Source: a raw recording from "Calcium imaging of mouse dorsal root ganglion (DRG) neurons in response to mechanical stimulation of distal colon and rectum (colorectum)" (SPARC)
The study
The authors remove mouse colorectum with spinal nerves and DRGs (T12 to S1) still attached, keep them in 32-34°C Krebs solution, stimulate the colorectum mechanically and chemically, and image the ganglia to find which neurons respond and where they lie.

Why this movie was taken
It is one of many routine recordings across ganglia, mice and stimuli, not chosen for its content. It shows the L2 ganglion of mouse 20200901 (saline group, sex not given). The file name indicates graded colorectal distension (15 to 60 mmHg); onset times are not recorded. "Lyr2" probably means a second focal layer. VGLUT2 sensory neurons express the calcium sensor GCaMP6f (VGLUT2-Cre x Ai95D), brighter when calcium rises; widefield. Only a small share of the neurons serve the colon. Left: fluorescence as deposited, reduced in size. Right: the same field, aligned, each spot's rise over baseline relative to its surroundings (black none, white 4%), lightly smoothed; whole-field changes are hidden, and movement, focus shifts, debris or dust can light it up. 175 frames, one in 7 of 1225, so brief events can be missed. Scale and frame times unknown; complete recordings in this series last about 30-35 s.

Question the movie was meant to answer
Do any neurons in this ganglion change their calcium signal during colorectal distension, and if so which, when and where?

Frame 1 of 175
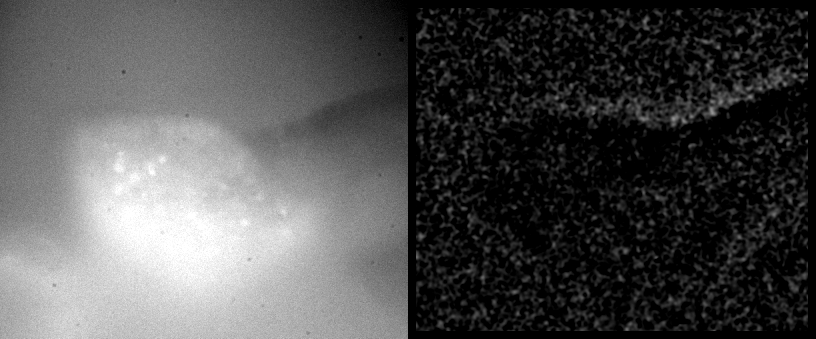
The L2 ganglion holds the cell bodies of sensory neurons whose peripheral axons run out through the spinal nerve and whose central axons run to the spinal cord. Few or none are likely to serve the colon: tracing in mice labels colonic neurons in lower thoracic to L1 and in L5 to S1 ganglia, with none reported at L2 [PMC11263295]. If any do, stretch of the gut wall should open mechanically gated channels in their endings. Spikes then travel to the ganglion, where they can invade the soma and open voltage-gated calcium channels. GCaMP6f in the VGLUT2 neurons should report this as a rise in one cell body, with repeated spikes summing because the sensor decays slowly. Graded pressure can therefore separate low-threshold from high-threshold afferents, or show that none in this focal layer serve the stretched segment.

For now the ganglion looks quiet. A cluster of compact somata near one end and a few toward the other already stand out in the raw fluorescence. This brightness could reflect strong sensor expression, sharp focus, or raised resting calcium in stressed cells, so it is not evidence of firing. The diffuse glow is probably out-of-focus neurons and fibres. No soma-sized rise stands above the noise in the response map. The band along the tissue border follows an edge between bright and dark regions, so it is not a firing cell; one frame cannot say whether movement or uneven brightness produces it.

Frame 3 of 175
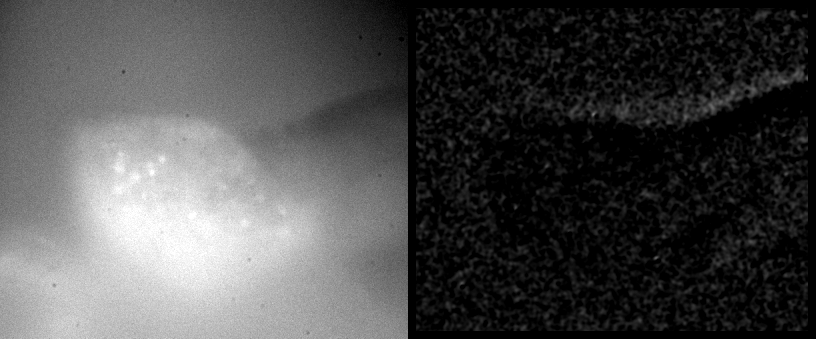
The L2 neurons remain quiet, with no cell body raising its calcium over this short interval, probably about 0.4 s if the recording has the usual length for the series. The bright somata in the cluster and toward the other end keep their places, and none shows a rise of its own in the response map. That steadiness fits high resting fluorescence better than ongoing bursts, although it cannot separate strong expression from raised resting calcium.

The whole field dims by a few percent, including the cell-free surroundings, so bleaching or settling illumination is likelier than a shared fall in neuronal calcium. The band along the tissue border weakens with it while the ganglion hardly shifts. Uneven dimming of bright tissue and darker surroundings therefore explains the band better than displacement or firing. Two new specks are much smaller than a soma and coincide with fixed dust, so they are not responding neurons.

Nothing in these frames shows whether the gut is being stretched yet, so silence here says nothing about threshold.

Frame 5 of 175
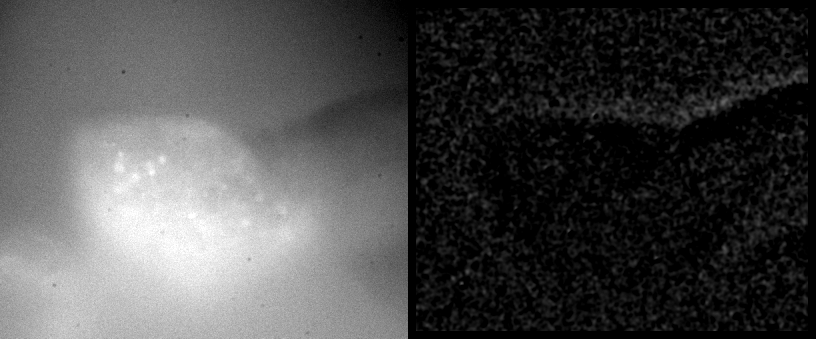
The L2 neurons show no distension response yet. The clustered somata and those toward the other end stay in place, and none develops a calcium rise of its own. A faint, roughly soma-sized patch among the neurons toward that other end sinks back into the noise; it never cleared the flicker between frames, so I would not count it as a firing neuron.

The ganglion's diffuse glow keeps dimming in the raw fluorescence, and the cell-free surroundings dim with it. Such a shared fall fits photobleaching or settling illumination better than many sensory neurons lowering their calcium together, or a focus change confined to the tissue. The band along the tissue border fades in step with this dimming while the ganglion stays put, so it probably marks uneven dimming across an edge rather than tissue settling.

If any colonic afferents have their somata in this layer, they are either not yet being stretched or firing too little to raise somatic calcium detectably.

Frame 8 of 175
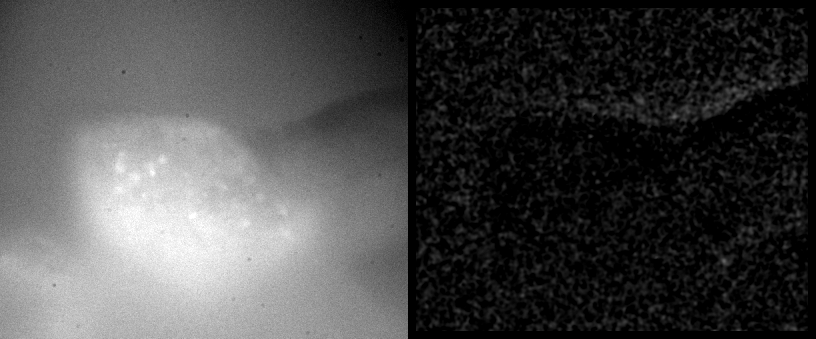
The ganglion starts to move at about frame 8, while its L2 neurons still show no clear distension response. All the somata begin to slide together relative to the fixed dust, by well under a tenth of a cell width so far. A companion recording of this ganglion at another focal layer starts the same shift within a frame or so of this one, which random drift would not do. A timed event, perhaps the first pressure step pulling on the gut and its nerve, is therefore possible, but nothing here records the pressure.

Neither the clustered somata nor those toward the other end develop a sustained calcium rise. Any colonic afferents in this layer are silent, or firing too sparsely to lift somatic GCaMP6f above the noise.

One faint, compact spot brightens in the response map beyond the sharply focused somata, at the ganglion's far margin. A weaker glow was already there by frame 3, it lies on the fading strip along that margin, and no distinct soma is visible beneath it. Uneven dimming or the starting movement explains it at least as well as a calcium rise. The ganglion's glow is still falling without reversal, as bleaching or settling illumination would predict.

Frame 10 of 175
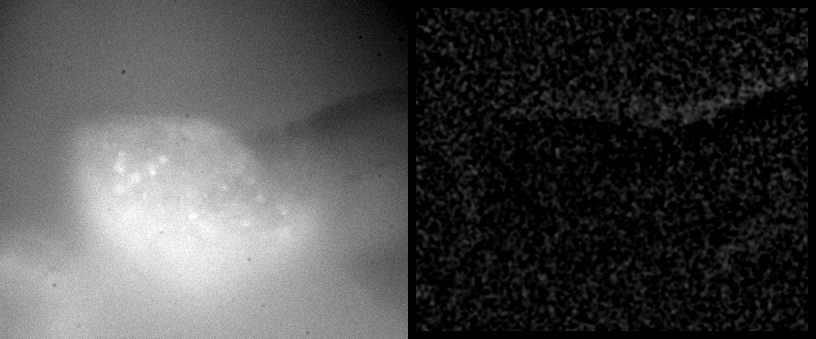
The ganglion completes a small, quick shift, probably within half a second, while its L2 neurons still show no distension response. The somata slide together by about a tenth of a cell width, and none in the cluster or toward the other end raises its calcium above the flicker. A timed pull through the attached gut or nerve would move them all like this, but a valve or bath disturbance could look the same.

The faint spot at the ganglion's far margin held through the shift's start and is now fading. It did not grow, as the signal of a neuron firing repeatedly should. A brief calcium transient in an out-of-focus cell could decay on this scale, but with no soma visible there, and tissue moving and dimming unevenly at that edge, I would not count it as a responding afferent.

The band along the tissue border keeps fading as a continuous strip, at the pace of the general dimming. Colonic afferents in this layer, if any, remain undetected.

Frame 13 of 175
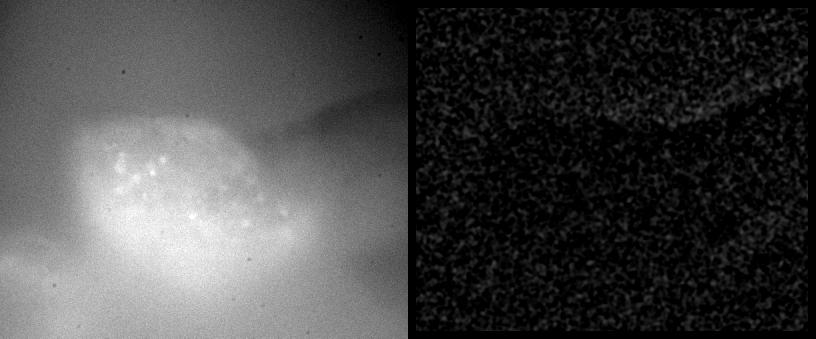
The L2 neurons remain quiet as the ganglion holds close to its new position. Neither the clustered somata nor those toward the other end raise their calcium above the flicker between frames. A faint fleck beside the cluster sinks back into the noise within a frame or two. It was narrower than a soma and never built up, as summed spikes from a sustained afferent discharge should, so I would not count it as a response.

The band along the tissue border keeps fading, first over the ganglion's own margin and more slowly along the neighbouring edge. It did not jump when the ganglion moved, and it still tracks the general dimming, so it is not a record of tissue relaxing.

If the shift a moment ago marked the start of a low-pressure stretch, any colonic afferents in this layer have not fired enough to be detected. Without a pressure trace that remains a guess.

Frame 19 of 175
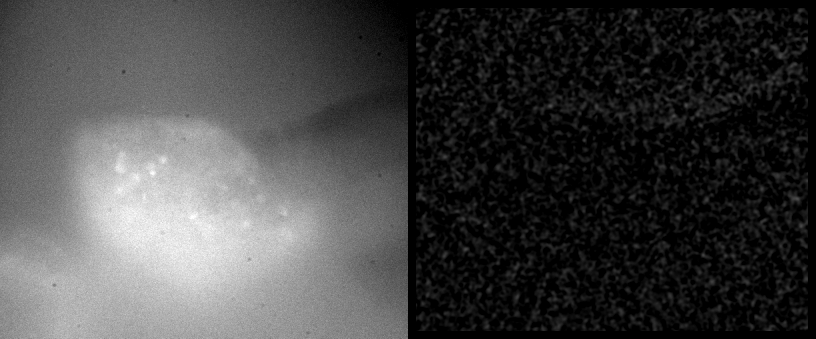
The L2 neurons stay at their resting calcium level through this interval, probably about 1.2 s if the recording has the usual length. The clustered somata and those toward the other end hold their places to within a few hundredths of a cell width, and none develops a rise in the response map. An afferent discharging steadily would have had time to build a summed GCaMP6f signal here, so any colonic neuron in focus is either not being driven or is firing too few spikes to detect.

The ganglion stays in its shifted position with only slight creep. The band along the tissue border thins gradually and is now barely above the noise, without ever resolving into individual cells. Its slow, one-directional fade follows the dimming of the whole field, so uneven bleaching or settling illumination explains it better than drifting tissue.

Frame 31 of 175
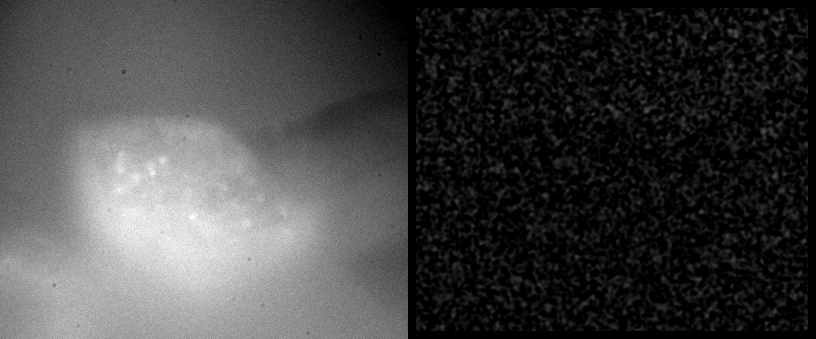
The sharply focused L2 neurons remain at their resting calcium level for probably another 2.4 s. Neither the clustered somata nor those toward the other end show a rise that outlasts the flicker. The ganglion holds its shifted position for most of the interval and only starts to swing back in the last frames, at nearly the same time as in the companion recording.

One faint patch builds slowly beside the cluster, at the ganglion's margin, from about frame 20 to the end of the interval. It amounts to a few tenths of a percent, lies next to fixed dust and has no distinct soma beneath it. A deep neuron firing weakly could look like this, but so could a slow focus change at the margin, and I would not call it a response.

The band along the tissue border has almost dissolved into the noise, leaving that edge easier to search. Sustained firing in a sharply focused neuron should have built up a visible GCaMP6f signal over this stretch. Colonic afferents with somata in this layer, if present, are therefore silent or firing sparsely.

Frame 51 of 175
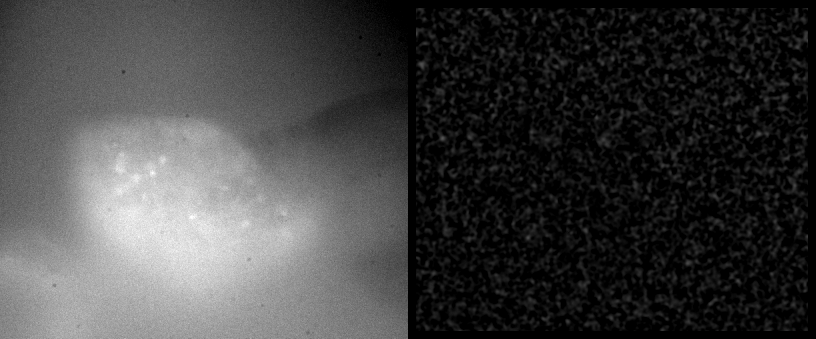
The ganglion swings back and then shifts away again, while its sharply focused L2 neurons stay at resting calcium for probably another 4 s. All the somata slide back together over frames 30 to 37, hold briefly, then jump away between frames 39 and 40 by close to a tenth of a cell width. The companion recording does the same within about two frames. A repeat this well timed points to the stimulus sequence acting through the gut and nerve, or to its valves, rather than drift. Published recordings from this kind of preparation used computer-controlled pressure steps [PMC6513768]; this may be the second, although the pressure itself is not recorded.

Neither the cluster nor the somata toward the other end gain a rise of their own. Two weak patches do appear away from them. One, in the bright diffuse glow beyond the cluster, hovers near the noise from about frame 33. The other lies between the cluster and the sharp margin opposite that glow, hints at frames 46 to 48 and stands out at frame 51, several seconds after the shift began if the first hint is ignored and about one second if it is not. It could be a deep neuron starting to fire, so it needs watching.

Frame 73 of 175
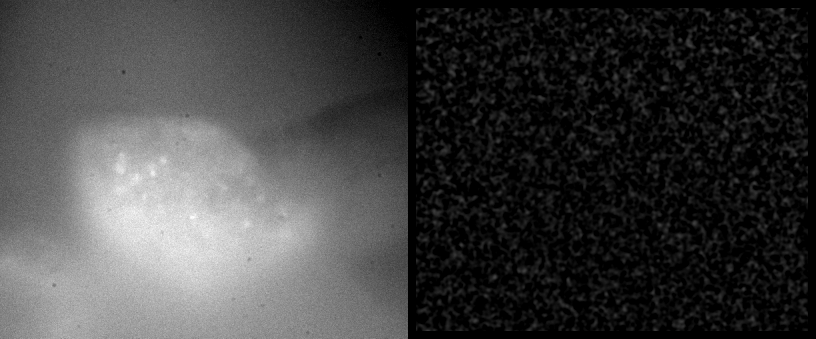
One weak, soma-sized rise now holds for about 2.5 s in this layer of the L2 ganglion. The patch between the cluster and the sharp margin stays clearly above the rest of the ganglion from frame 51 to 64, reaching about 0.7%, and weakens around frames 65 to 72. That dip coincides with the ganglion swinging back, and by frame 73 the tissue has shifted away a third time, again in step with the companion recording.

A deep colonic neuron that fires while the gut is stretched and pauses between steps would behave this way. But the rise took seconds to build, far slower than GCaMP6f responds to a burst, and no distinct soma lies beneath it. The companion recording shows a similar glow in this part of the ganglion, but about one cell width away, so the two need not be the same cell. An out-of-focus object sliding with the tissue remains possible. I would call it a candidate, not an identified colonic afferent.

The sharply focused somata in the cluster and toward the other end raise no calcium of their own.

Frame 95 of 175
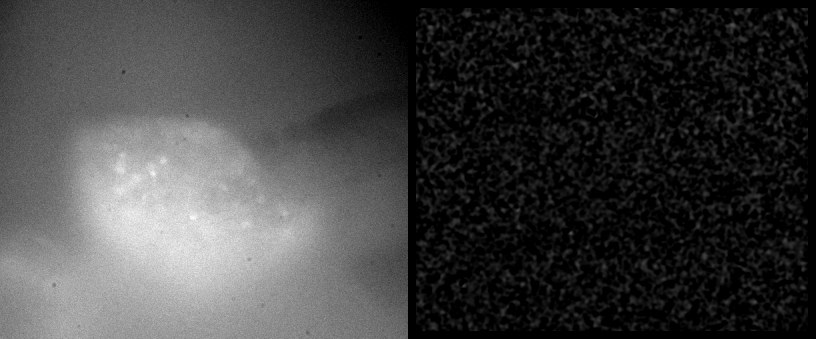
The candidate patch between the cluster and the sharp margin brightens again while the ganglion is held shifted for the third time. It is visible from about frame 74, peaks near frame 86 and has nearly sunk into the noise by frame 95, spanning probably 4 s. A deep neuron driven by stretch could produce this return. However, the patch stays below 1%, its centre wanders by about half a cell width, and its strength can largely be explained by the ganglion's displacement in this interval. Tissue moving through the blur of an out-of-focus object is therefore as good an explanation as calcium entry.

The clustered somata and those toward the other end stay at resting calcium. A sustained rise of only 1% in one of them should stand out over a plateau this long, so these cells are not firing steadily. Published recordings counted much faster events, at least 3% within 0.2 s [PMC6513768]. If these shifts do mark pressure steps, three have now passed without a response from a sharply focused neuron.

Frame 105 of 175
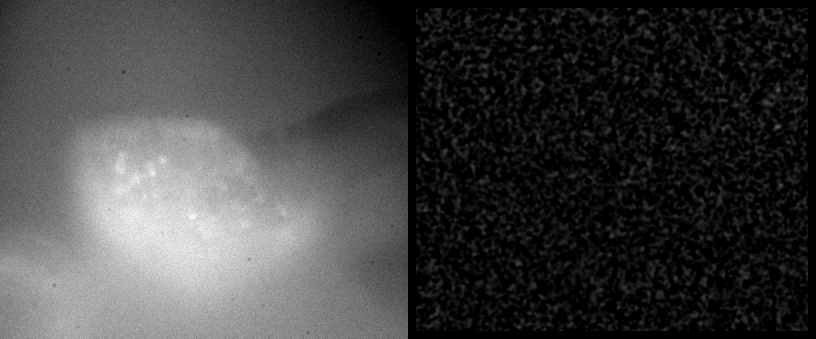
The ganglion swings back over frames 97 to 99, holds for about a second, and at frame 105 starts to shift away again, so the cycle of movement continues. Its return and departure fall within about two frames of those in the companion recording. That timing favours the stimulus sequence over tremor or slow drift.

The candidate patch between the cluster and the sharp margin is gone while the ganglion is back. That would fit a neuron falling silent between stretches, but equally a signal created by displacement. Neither the clustered somata nor those toward the other end develop a rise of their own; small changes in their crispness stay within the noise of single frames.

Two faint flecks appear in the current frame beyond the ganglion, near the tissue border, where no somata are visible. They come as the tissue begins to move and do not count as afferent activity.

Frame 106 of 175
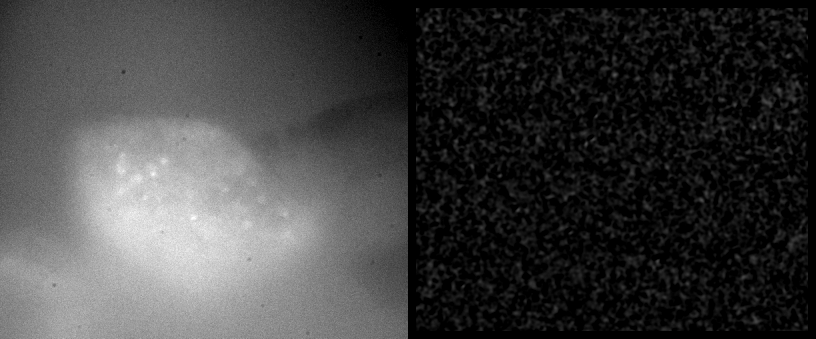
The ganglion jumps in this single step, probably 0.2 s, while its L2 neurons still show no distension response. All the somata move together by about a tenth of a cell width, making roughly a fifth since frame 104, the largest shift so far. A fourth and strongest pressure step pulling on the gut and nerve would explain both the timing and the size, although no pressure trace confirms it.

None of the somata in the cluster or toward the other end gains a rise of its own. A stretch-driven volley should pick out the few neurons that serve the colon, not carry cells across the whole ganglion together, so this is movement rather than firing.

The flecks beyond the ganglion merge into a vague, patchy haze wider than a cell. With no somata visible there, displaced neighbouring tissue is the likeliest cause. Any colonic afferents in this layer remain undetected.

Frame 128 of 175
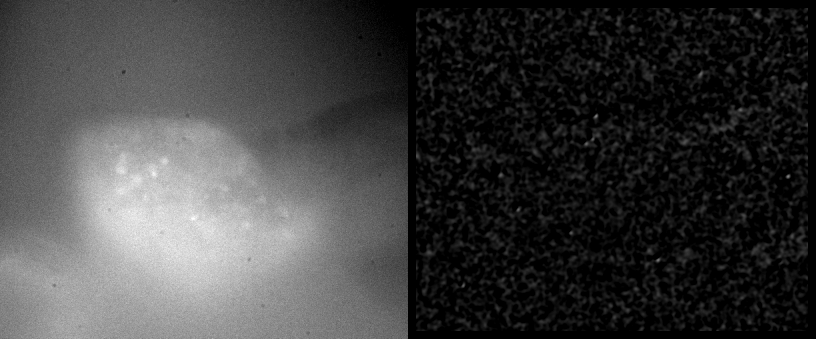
The ganglion stays pulled to its farthest position for the whole interval, probably 4 to 5 s, and its sharply focused L2 neurons remain at resting calcium. Each of the four held shifts has lasted about 23 to 25 frames, and the later ones have reached progressively farther. Published distension in this preparation used four steps of 15, 30, 45 and 60 mmHg lasting 5 s each [PMC6513768], so this is probably the top step, one sampled frame then being about 0.2 s. A 1% rise sustained over such a step should be detectable in the clustered somata or those toward the other end, and none shows it.

The candidate patch between the cluster and the sharp margin gives only a brief, near-noise rise at about frames 109 to 110, although the displacement is now greatest. An afferent that fired during the middle steps should fire at least as well here, which weakens the case for it. A weak patch in the diffuse glow beyond the cluster also rises around frames 111 to 119 and is gone before the shift ends.

Several tiny specks appear and hold, but they are much narrower than a soma and most lie over fixed dust, as expected when displaced tissue is aligned. The uneven band along the neighbouring tissue's border is probably that edge displaced.

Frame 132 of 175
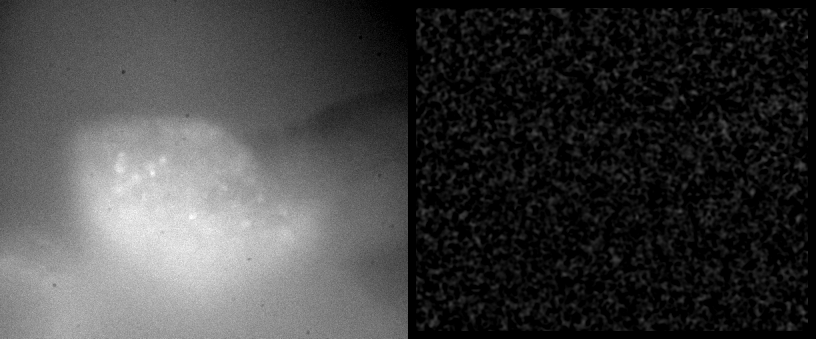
The ganglion springs back at frame 130, probably as the fourth pressure step is released, while its L2 neurons still show no distension response. The somata in the cluster and toward the other end slide together by over a tenth of a cell width relative to the fixed dust in one sampled step, then more slowly, and none gains a soma-sized calcium rise.

The tiny specks fade together within about two frames, probably 0.4 s, both inside and outside the ganglion, and the band along the neighbouring tissue's border breaks up with them. Calcium clearing from separate neurons would not be expected to end in step with changes in tissue lacking visible somata, so the shared movement explains this better.

The companion recording returns one frame later after the same series of shifts. Bath flow or chance disturbance would hardly repeat so exactly, so the movement probably marks when the stimulus, or its valves, acted. It still gives no sign of afferent firing and does not prove what pressure the gut wall felt.

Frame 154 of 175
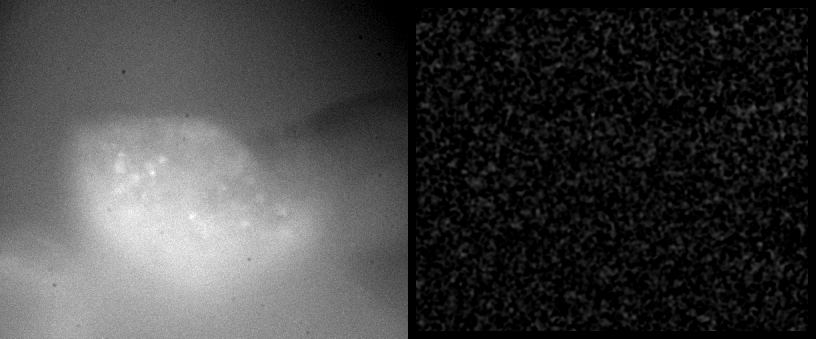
The L2 neurons stay at resting calcium for probably another 4 to 5 s, with no late distension response. The clustered somata and those toward the other end raise no calcium of their own, and the candidate patch stays within the noise, so there is no discharge after the last shift is released.

The ganglion creeps back to about the place it held between its earlier shifts and then stays there; no fifth shift follows. Tissue that recoils quickly and then creeps is behaving viscoelastically, as a tethered gut and nerve might after being unloaded. A faint, uneven strip lingers along the neighbouring tissue's border, and a tiny speck lies over fixed dust at the ganglion's margin. Both are barely above the noise and fit the small remaining offset better than calcium entry.

If the four held shifts were the pressure steps, this is the recovery period. Sustained firing by sharply focused neurons looks unlikely throughout; sparse spikes or activity in deeper colonic afferents could still have been missed.

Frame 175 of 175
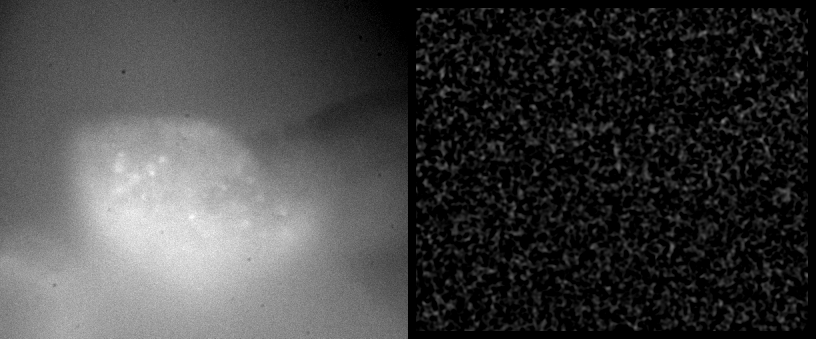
The L2 neurons end the recording at resting calcium, with no distension response in any sharply focused soma. Over probably the last 4 s the ganglion stays nearly still, the clustered somata and those toward the other end show no rise, and the candidate patch between the cluster and the sharp margin does not return.

Only in the last frame does the response map brighten, and it does so as fine grain everywhere, including beyond the ganglion where no somata are visible. Noise, less averaged at the recording's end, explains that better than a late volley.

The sharply focused neurons therefore went through four held shifts, probably the four pressure steps, without sustained firing. Few or none of them are likely to serve the stretched segment, which agrees with tracing that places colonic neurons mainly in ganglia above and below L2 [PMC11263295]. The patch that brightened in the second and third shifts is too weak, slow and blurred to name as an afferent. Sparse spikes and deeper somata could have been missed, so one layer cannot show that L2 lacks colonic afferents.

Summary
L2 sensory neurons with colonic endings should convert gut stretch into spikes. Spikes that invade the soma open calcium channels, and GCaMP6f sums closely spaced ones into a soma-sized rise. No sharply focused soma showed one. Times assume about 0.2 s per sampled frame.

The ganglion was shifted and held four times, at frames 8-30, 40-63, 73-96 and 106-129 (about 1.5-6, 8-13, 14.5-19 and 21-26 s), by about a tenth of a cell width at first and a fifth at last. A companion recording of the same ganglion repeats this within about two frames, so it is probably the four pressure steps pulling on the tissue. Published steps were 15, 30, 45 and 60 mmHg for 5 s each [PMC6513768].

One weak patch, between the clustered somata and the sharp margin, rose to about 0.7% at frames 51-64 and again at 74-92, dipping as the ganglion swung back between. It was hardly visible in the fourth and largest shift. Two fainter slow patches, beside the cluster (frames 20-40) and in the diffuse glow (33-60 and 111-119), have no clear soma and no consistent link to the steps.

The tissue-border band faded with the general dimming. Specks over fixed dust came and went with the fourth shift. The last frame's grain, also present in frame 1, is noise.

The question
No neuron can be named as a responder. The sharply focused somata did not change: an artificial 1% rise lasting about 3 s would have been detected, and none of them showed one. The only candidate is the patch of frames 51-92. It is more than noise, but it builds over seconds, has no distinct soma, wanders by about half a cell width, and fails to return in the largest shift as a stretch afferent should. An out-of-focus neuron or an out-of-focus object moving with the tissue would both fit.

The movie answers partly. It cannot exclude isolated spikes, deeper neurons or events between sampled frames. The shifts suggest when the steps came, but no pressure trace confirms it. Tracing reports colonic neurons in ganglia up to L1 and from L5 down, with none at L2 [PMC11263295], so silence here is expected, though one layer cannot prove it.

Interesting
1. The ganglion's movement reads like a record of the stimulus: four held shifts, about 33 frames apart, with the largest last. I am confident of the movement and its repeat in the companion recording; the link to pressure is an inference. Valve action could contribute. A synchronized pressure trace and a run with the gut disconnected would test it.

2. The companion recording shows a stronger slow glow about one cell width from this movie's candidate, also during the second and third shifts and fading in the fourth. They could be neighbouring deep neurons or one out-of-focus object. A focal stack through that spot with repeated distension, and motion-matched controls without pressure, would separate these.

3. A few somata are much brighter at rest, and the whole field, cell-free regions included, dims early without recovering. The resting brightness could be expression, focus or raised calcium. The shared dimming is more likely bleaching or settling illumination than calcium. A calcium-independent reference label, a final high-potassium challenge and unstimulated recordings would help.

